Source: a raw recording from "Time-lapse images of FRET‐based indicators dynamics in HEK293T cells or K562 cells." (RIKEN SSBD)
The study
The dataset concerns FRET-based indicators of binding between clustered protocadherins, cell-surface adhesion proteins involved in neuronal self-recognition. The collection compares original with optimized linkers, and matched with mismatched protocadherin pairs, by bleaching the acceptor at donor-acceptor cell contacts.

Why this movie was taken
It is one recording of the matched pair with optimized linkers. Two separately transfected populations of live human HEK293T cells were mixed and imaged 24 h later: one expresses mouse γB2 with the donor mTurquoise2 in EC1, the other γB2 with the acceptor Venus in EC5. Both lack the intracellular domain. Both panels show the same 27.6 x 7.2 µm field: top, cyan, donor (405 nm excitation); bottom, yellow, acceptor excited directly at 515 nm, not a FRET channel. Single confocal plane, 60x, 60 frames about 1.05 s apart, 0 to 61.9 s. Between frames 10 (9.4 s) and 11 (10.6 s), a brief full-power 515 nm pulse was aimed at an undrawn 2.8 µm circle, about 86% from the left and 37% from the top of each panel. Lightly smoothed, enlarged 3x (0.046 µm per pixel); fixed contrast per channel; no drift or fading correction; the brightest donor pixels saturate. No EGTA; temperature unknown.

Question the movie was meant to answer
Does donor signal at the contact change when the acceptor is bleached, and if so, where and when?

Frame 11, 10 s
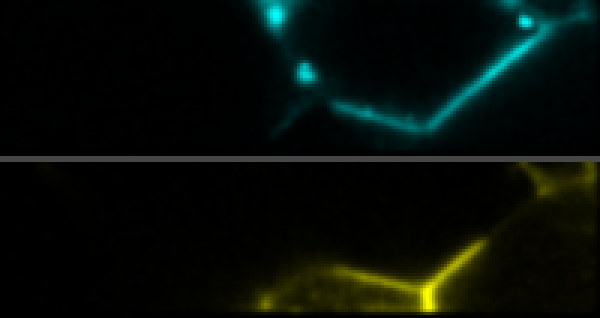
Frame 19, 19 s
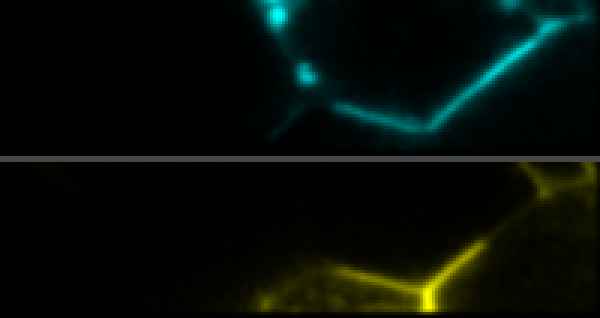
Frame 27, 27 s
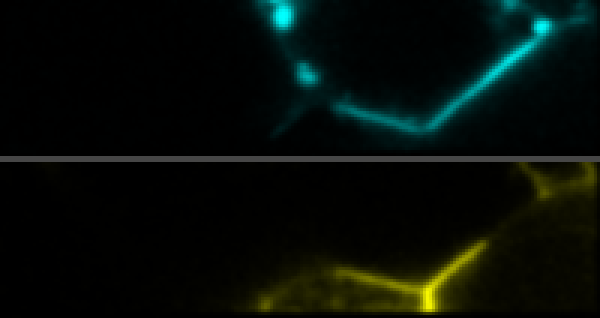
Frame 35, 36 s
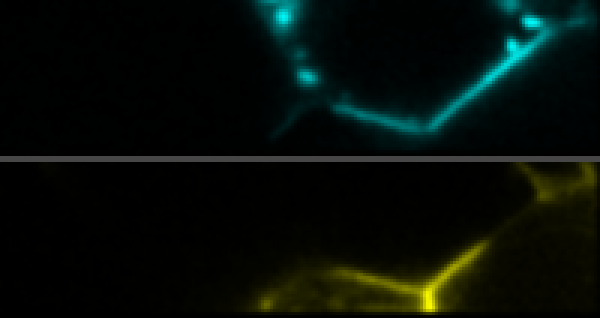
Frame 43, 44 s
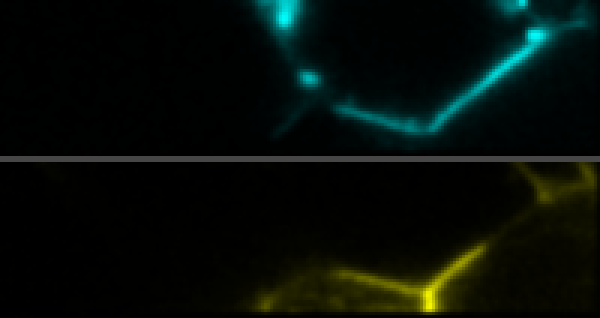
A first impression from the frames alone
Acceptor γB2 keeps a sharp bleach edge for 51 s although it lacks its intracellular domain. Seen: the gap does not refill, and its lower edge stays as narrow as just after the pulse. Established: freely diffusing membrane proteins would typically blur an edge over micrometres in this time. Inference: the truncated protein cannot be anchored through its own intracellular domain, so the immobility probably comes from extracellular trans binding and cis assembly. The movie shows that the protein mixes little, but not why.

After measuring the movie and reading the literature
Tailless protocadherin hardly moves within cell contacts
When a patch of fluorescent, tail-deleted protocadherin was bleached at contacts between cells, the dark patch stayed almost empty and most of its edges stayed sharp for nearly a minute, so the protein barely moves along the contact even though it lacks the part that could tie it to the inside of the cell; why it stays put was not tested.

The decisive tests of cause are missing: no binding mutant, mismatched pair, EGTA or cleanly bleached free membrane is available. What follows establishes slowness, not its reason.

The movie was made to read FRET, but its bleach pulse doubles as a mobility test. If tailless γB2 drifted freely, the dark patch should blur and fill. Following the contact frame by frame, the lower Venus edge has a width (sigma) of 0.36 µm just after the pulse and 0.39 µm at the end, within scatter. Two fits put apparent diffusion below about 0.0005 µm²/s; synthetic diffusion of 0.001 would have been detected. Strip width and ridge tracking do not matter. The bleached contact stays at 10% of its former Venus.

The gap persists in 6 of 6 movies, with both linker versions; haze-subtracted recovery is at most about 4%. Not everything is still: gap Venus rises by 2-4 points in the first seconds in all six, so raw recovery from frame 11 is 3-8%. Nine of 11 edges give 0.001 µm²/s or less; one in other5 widens (0.32 to 0.57 µm), one in the retracting other6 contact could not be fitted, and two others have upper limits above 0.001. "Stays sharp" is usual, not universal.

Why? The protein's own intracellular domain is absent. Donor brightening shows trans pairs at the patch. Venus just off the contact partly refills (40% in other2, about 15-18% elsewhere) while the contact does not, but that pool may be internal. In other5 an unbleached dip held its place from before the pulse, arguing against light-made crosslinking unless it is contact shape.

Literature allows an ectodomain assembly: γB4 without its intracellular domain forms ordered arrays at HEK contacts. But LI-cadherin, trapped by short-lived trans bonds, moves at 0.12 µm²/s, and tailless E-cadherin loses its specific immobile fraction, so immobility without a tail is not automatic. Trans bonds alone, cis assembly, indirect tethers and crowding cannot be separated here.

The source paper plots Venus in the bleached circle in Fig. 2d, so non-recovery is probably visible there, but the text read uses it only for FRET efficiency. I found no published mobility measurement for a clustered protocadherin. Observation confirmed; explanation partly supported. The next experiment is bleaching contact and free membrane in the same cell, with cis- and trans-dead mutants.

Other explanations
1. Non-specific membrane restriction (cortical fences, narrow cleft, crowding). For: a 31% immobile fraction even for E-cadherin without EC1 and tail. Against: here nearly everything is immobile, and LI-cadherin moves at 0.12 µm²/s in HEK293 contacts. About 0.12.
2. Trans bonds alone, unbinding slowly, without cis assembly. Fits all the data; not separable here. About 0.3 (inside the 0.7).
3. Indirect tethering through other proteins, such as endogenous partners with intact tails. Untested; about 0.1.
4. Crosslinking by the full-power pulse. For: every bleach edge was made by it. Against: other5's fixed dip away from the pulse and off-contact refill, both imperfect. About 0.05.
5. Measurement artefact. Against: arc-length tracking, fading reference, synthetic diffusion detected, and same result with other strip widths and a fixed ridge. Below 0.03 for the main result.
6. No source to refill from. Against: about 2.7 µm of bright contact adjoins the main edge and keeps its step; other movies have bright contact on both sides. Below 0.03.
The persistent donor step does not test donor mobility, because an incoming donor would also meet bleached acceptors.

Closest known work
Nearest: PMC3478510 (opened in parts): LI-cadherin FRAP in HEK293, 0.42 µm²/s free and 0.12 at contacts, trapped by trans bonds without firm cytoplasmic ties. Same kind of test and cell family, opposite outcome; its discussion cites mature E-cadherin plaques as up to 90% immobile. Left as new: a near-immobile result for a clustered protocadherin without its intracellular domain, with an edge-based limit on D.
PMC8593154 (opened; source): same movies; plots bleached-spot Venus for FRET, no mobility interpretation found.
PMC11830823 (opened in parts): γB4 without intracellular domain forms an ordered zigzag at HEK contacts, full-length does not; other isoform, fixed cells, no mobility found in passages read.
PMC4728362 (opened in parts): E-cadherin needs cis, trans and tail for specific immobilization; contrast.
PMC2500017 (opened in parts): septate-junction adhesion molecules poorly mobile, depending on adhesion and scaffolds.
PMC8901172 (opened in parts): describes protocadherin zipper model and liposome lattices; no mobility data found.
PMC4660814, PMC12157453, PMC3847041: keyword searches for FRAP or photobleaching terms gave no match.

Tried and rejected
Donor step as a test of partner exchange: rejected, since incoming donors would also be unquenched; the step also declines in other4 and other5 (-0.13 and -0.08 per min). Other6 far reference: rejected, the contact retracts; replaced by its plateau fade. o6_R late fit diverged. Haze as a free-membrane control: weak only. Partly bleached vertex and arms in main as a control: Venus 68 to 60, 46 to 44 and 48 to 34, but donor is present there and the structures move, so inconclusive. Gap narrowing in other6 (3.52 to 2.76 µm) and other2 (3.24 to 3.06), and lengthening in other4 (3.68 to 3.87): noted, not pursued.

